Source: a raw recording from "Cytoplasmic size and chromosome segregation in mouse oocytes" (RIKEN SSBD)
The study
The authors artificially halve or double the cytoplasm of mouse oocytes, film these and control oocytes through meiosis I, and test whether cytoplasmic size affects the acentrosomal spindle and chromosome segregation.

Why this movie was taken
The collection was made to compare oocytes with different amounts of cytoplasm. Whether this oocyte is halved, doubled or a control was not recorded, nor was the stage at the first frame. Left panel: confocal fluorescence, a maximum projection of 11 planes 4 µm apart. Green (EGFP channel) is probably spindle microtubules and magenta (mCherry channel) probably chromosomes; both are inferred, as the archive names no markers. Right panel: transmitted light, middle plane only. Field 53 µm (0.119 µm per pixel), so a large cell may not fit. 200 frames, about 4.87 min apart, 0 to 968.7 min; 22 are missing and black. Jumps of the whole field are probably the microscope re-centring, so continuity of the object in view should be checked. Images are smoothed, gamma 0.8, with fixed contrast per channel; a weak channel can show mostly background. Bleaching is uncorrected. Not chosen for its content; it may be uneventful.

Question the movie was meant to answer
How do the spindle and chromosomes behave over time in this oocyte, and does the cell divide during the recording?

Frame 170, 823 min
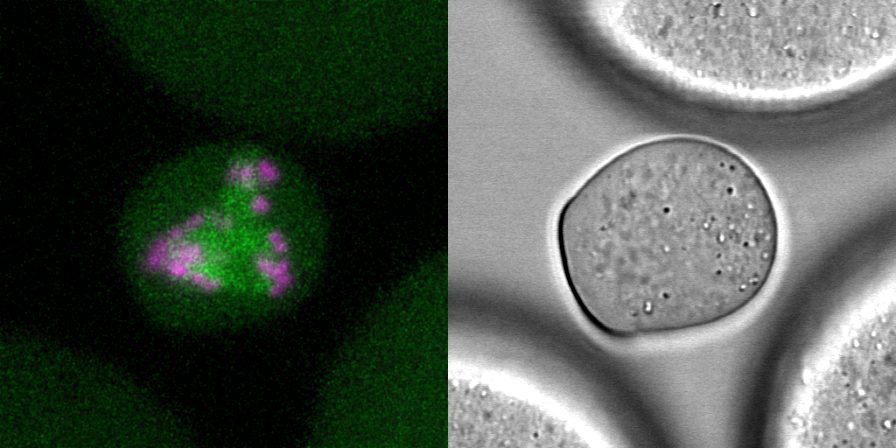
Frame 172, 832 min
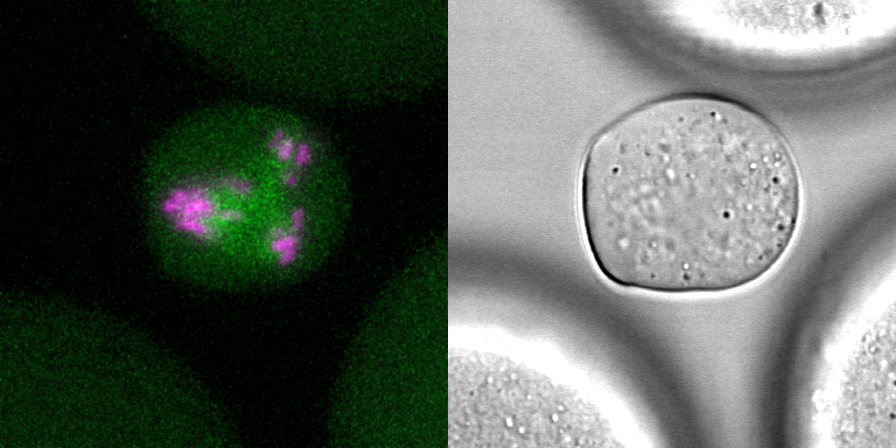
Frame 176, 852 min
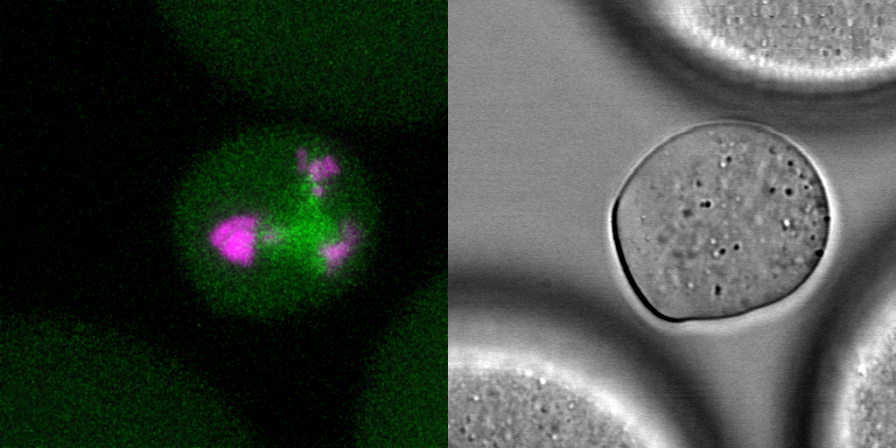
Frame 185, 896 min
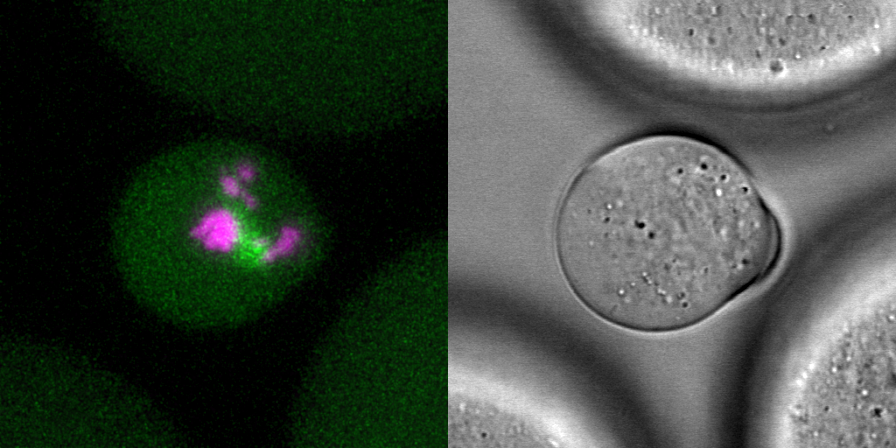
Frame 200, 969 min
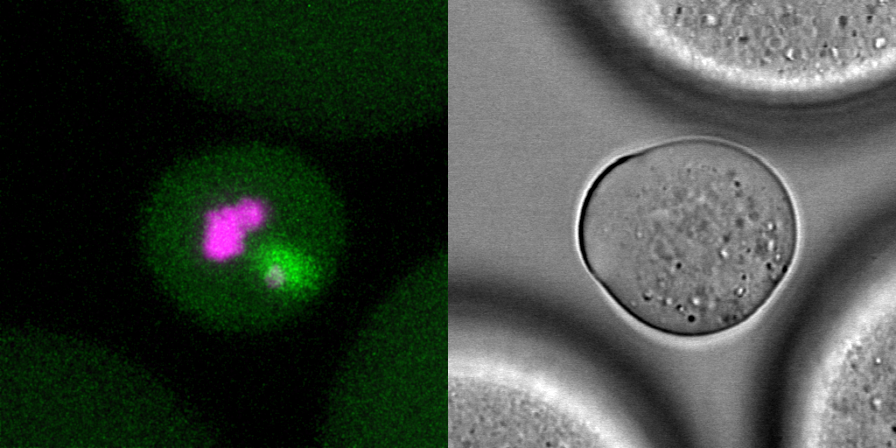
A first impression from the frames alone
One chromosome seems to stay inside the microtubules for over two hours while all the others clump, and the final microtubule patch surrounds it. Seen: one faint body trails from the large group at 828-832 min. A similar single body sits in the narrow microtubule bundle at 852, 857 and 881 min, in the short bundle at 896 min, beside the mass at 910 min, and within the new microtubule patch at 939 and 969 min. The large chromatin mass beside the patch is then almost free of microtubules. Notes 17 and 19 treated the trailing bodies as absorbed and the late body as a stray, without linking them. Known: in oocytes, chromatin promotes microtubule assembly through Ran-GTP, so the largest chromatin mass would be expected to hold the most microtubules. Inference: the body may be the only chromosome still attached, or organizing centres may have left with it, while compacted chromatin lost its ability to attach or nucleate. If real, microtubule support here follows chromosome state or attachment more than chromatin amount. Identity between frames is inferred, and several bodies were trailing at 832 min.

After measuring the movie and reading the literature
Lone chromosome beside clumped ones: two bodies, not one
In one small cell, probably a polar body, the chromosomes clump outside the microtubules and one straggler ends up inside them, but the straggler seen early and the one seen at the end are most likely two different bodies.

This is one event in one cell, seen only as a maximum projection with 4 µm planes and five-minute steps. Depth tracking, which would decide it, cannot be done.

Late in the recording the view moves to a small cell about 22 µm across with its own spindle. A similar cell is nearby at frames 116-118, before the filmed oocyte divides, and this oocyte's polar body is a separate object at 141-142. It is probably a neighbour's first polar body; this is inferred.

The small cell's chromosomes move into three groups at about 813-832 min, without division. The first reader proposed that one chromosome stays in the microtubules from then to the end. The separate pictures are real: a single body (A) lies in the bundle to 896 min, and a single body lies within the patch outline in 10 of 10 scored frames from 915 to 969 min.

The link between them probably fails. A second body (B) comes off a small group at 862-866 min, and both give separate peaks in 5 of 7 frames from 179 to 185. Between 185 and 186 the lone body fits B better in place, size and brightness; all 26 overlapping landmark subsets agree. Against this, B misses its predicted place by 22 px and A's signal halves. I give B about 80%.

The bare mass is ordinary. In anaphase I of 4 of 4 oocytes, chromatin also falls to about zero on the same scale, for about 50-70 min in the three that can be timed. In the small cell it is bare for about 29 min, then overlapped by green, then bare for at least 49 min. This does not show exit from M phase, nor any special chromatin state.

The patch is less simple than I first thought. Green is present in all 34 available frames, and at 190-191 there are two patches, one without a lone body. That favours old-spindle microtubules over a new structure made by the body. But excess green doubles from frame 188 to 193 while whole-cell green is steady, and patch and body then move together. End-on viewing, overlap with the mass and cell rotation could produce these; regrowth or a supporting role for the body is not excluded. Cause is untested.

The nearest paper opened reports midzone stragglers in mouse eggs in anaphase II (PMC6680117). What is left as new is a three-way anaphase in a probable polar body, for which I found no print account. The source paper could not be read; its abstract does not mention it.

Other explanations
1. One chromosome (A) stays in the microtubules throughout (first reader). For: A was deeper in green than B until 185; bodies can cross in a projection; B moves against the rotation. Against: positions (26 of 26 landmark subsets), size and brightness at 185-186, and the stub afterwards. About 20%.
2. The lone body (B) helps sustain or regrow the patch through Ran-GTP, attachment or organising centres. For: inside the outline in 10 of 10 scored frames, moves with the patch from 193 (r 0.86, 0.94), and excess green doubles from 188 to 193. Against: a second patch at 190-191 has no lone body, the body is off-centre, and cell rotation would move both together. Cause untested. About 20%.
3. Compacted chromatin has lost the ability to nucleate. Agrees with bare masses in 4 of 4 ordinary anaphases, so it would be a normal anaphase feature rather than something peculiar here. Not separable from the best explanation.
4. Regrowth of microtubules as the next spindle begins (re-entry). For: the green rise; in meiosis I microtubules return after a similar spell. Against: they return away from the large mass, whereas in meiosis I they return on the chromatin. About 15%.
5. The body lies above or below the patch. Planes 4 µm apart and a maximum projection allow this; it dims at 196-198. About 30% for part of the time.
6. Dying cell. Outline stays smooth in transmitted light, cell diameter 21.7-21.9 µm at 193-200. About 10%.
7. Bleed-through or display artefact: not supported.

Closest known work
NEAREST OPENED: PMC6680117 (opened by passages): lagging chromatids at the midzone in 15% of 71 mouse eggs in anaphase II; no micronuclei, fewer than 10% of laggards missegregated. Same: stragglers among anaphase microtubules. Differs: fertilisable eggs with two-way anaphase. It calls the first polar body deteriorating. Left as new: a straggler in a three-way anaphase in a probable polar body, with no division, in one cell.
PMC2664963 (opened by passages): a distinct midzone in anaphase II of mouse eggs, including DNA-bead spindles. Same: midzone microtubules apart from chromatin. Differs: no lone chromosome retained.
PMC8786303 (opened by passages): review of chromosome clustering by Ki-67 at mitotic exit. Same: clumping. Differs: somatic cells.
PMC3179692 (not opened; abstract): chromosome-induced spindle and cortex forces in polar body extrusion. Differs: no division inside a polar body in the abstract.
PMC2719800 (not opened): multipolar anaphases are very rare in cancer cells. Differs: cell type.
No paper on three-way anaphase inside a mouse first polar body was found in checks.

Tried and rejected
Single continuous track from 828 to 969 min: rejected as less likely. Bleed-through: not supported. My first claim that the mass stayed bare for 125 min: withdrawn, since green lies over or beside it at 184-189. My first claim that the patch simply shrinks: withdrawn; outline area falls (3660 to 2635 px) but excess green doubles from 188 to 193 and then stays level. Integrated intensity as identity test: weak, contaminated near groups. In a check the largest chromatin component is probably another group at frames 165-167; those values are not used. Replication in polar bodies: other4's small cell stays metaphase-like with off-plate chromosomes to frame 200, other3's still has a spindle at 139; neither tests it. Cell identity: a small cell with a spindle is present at 116-118, before this oocyte's anaphase; that it is the same cell is inferred.

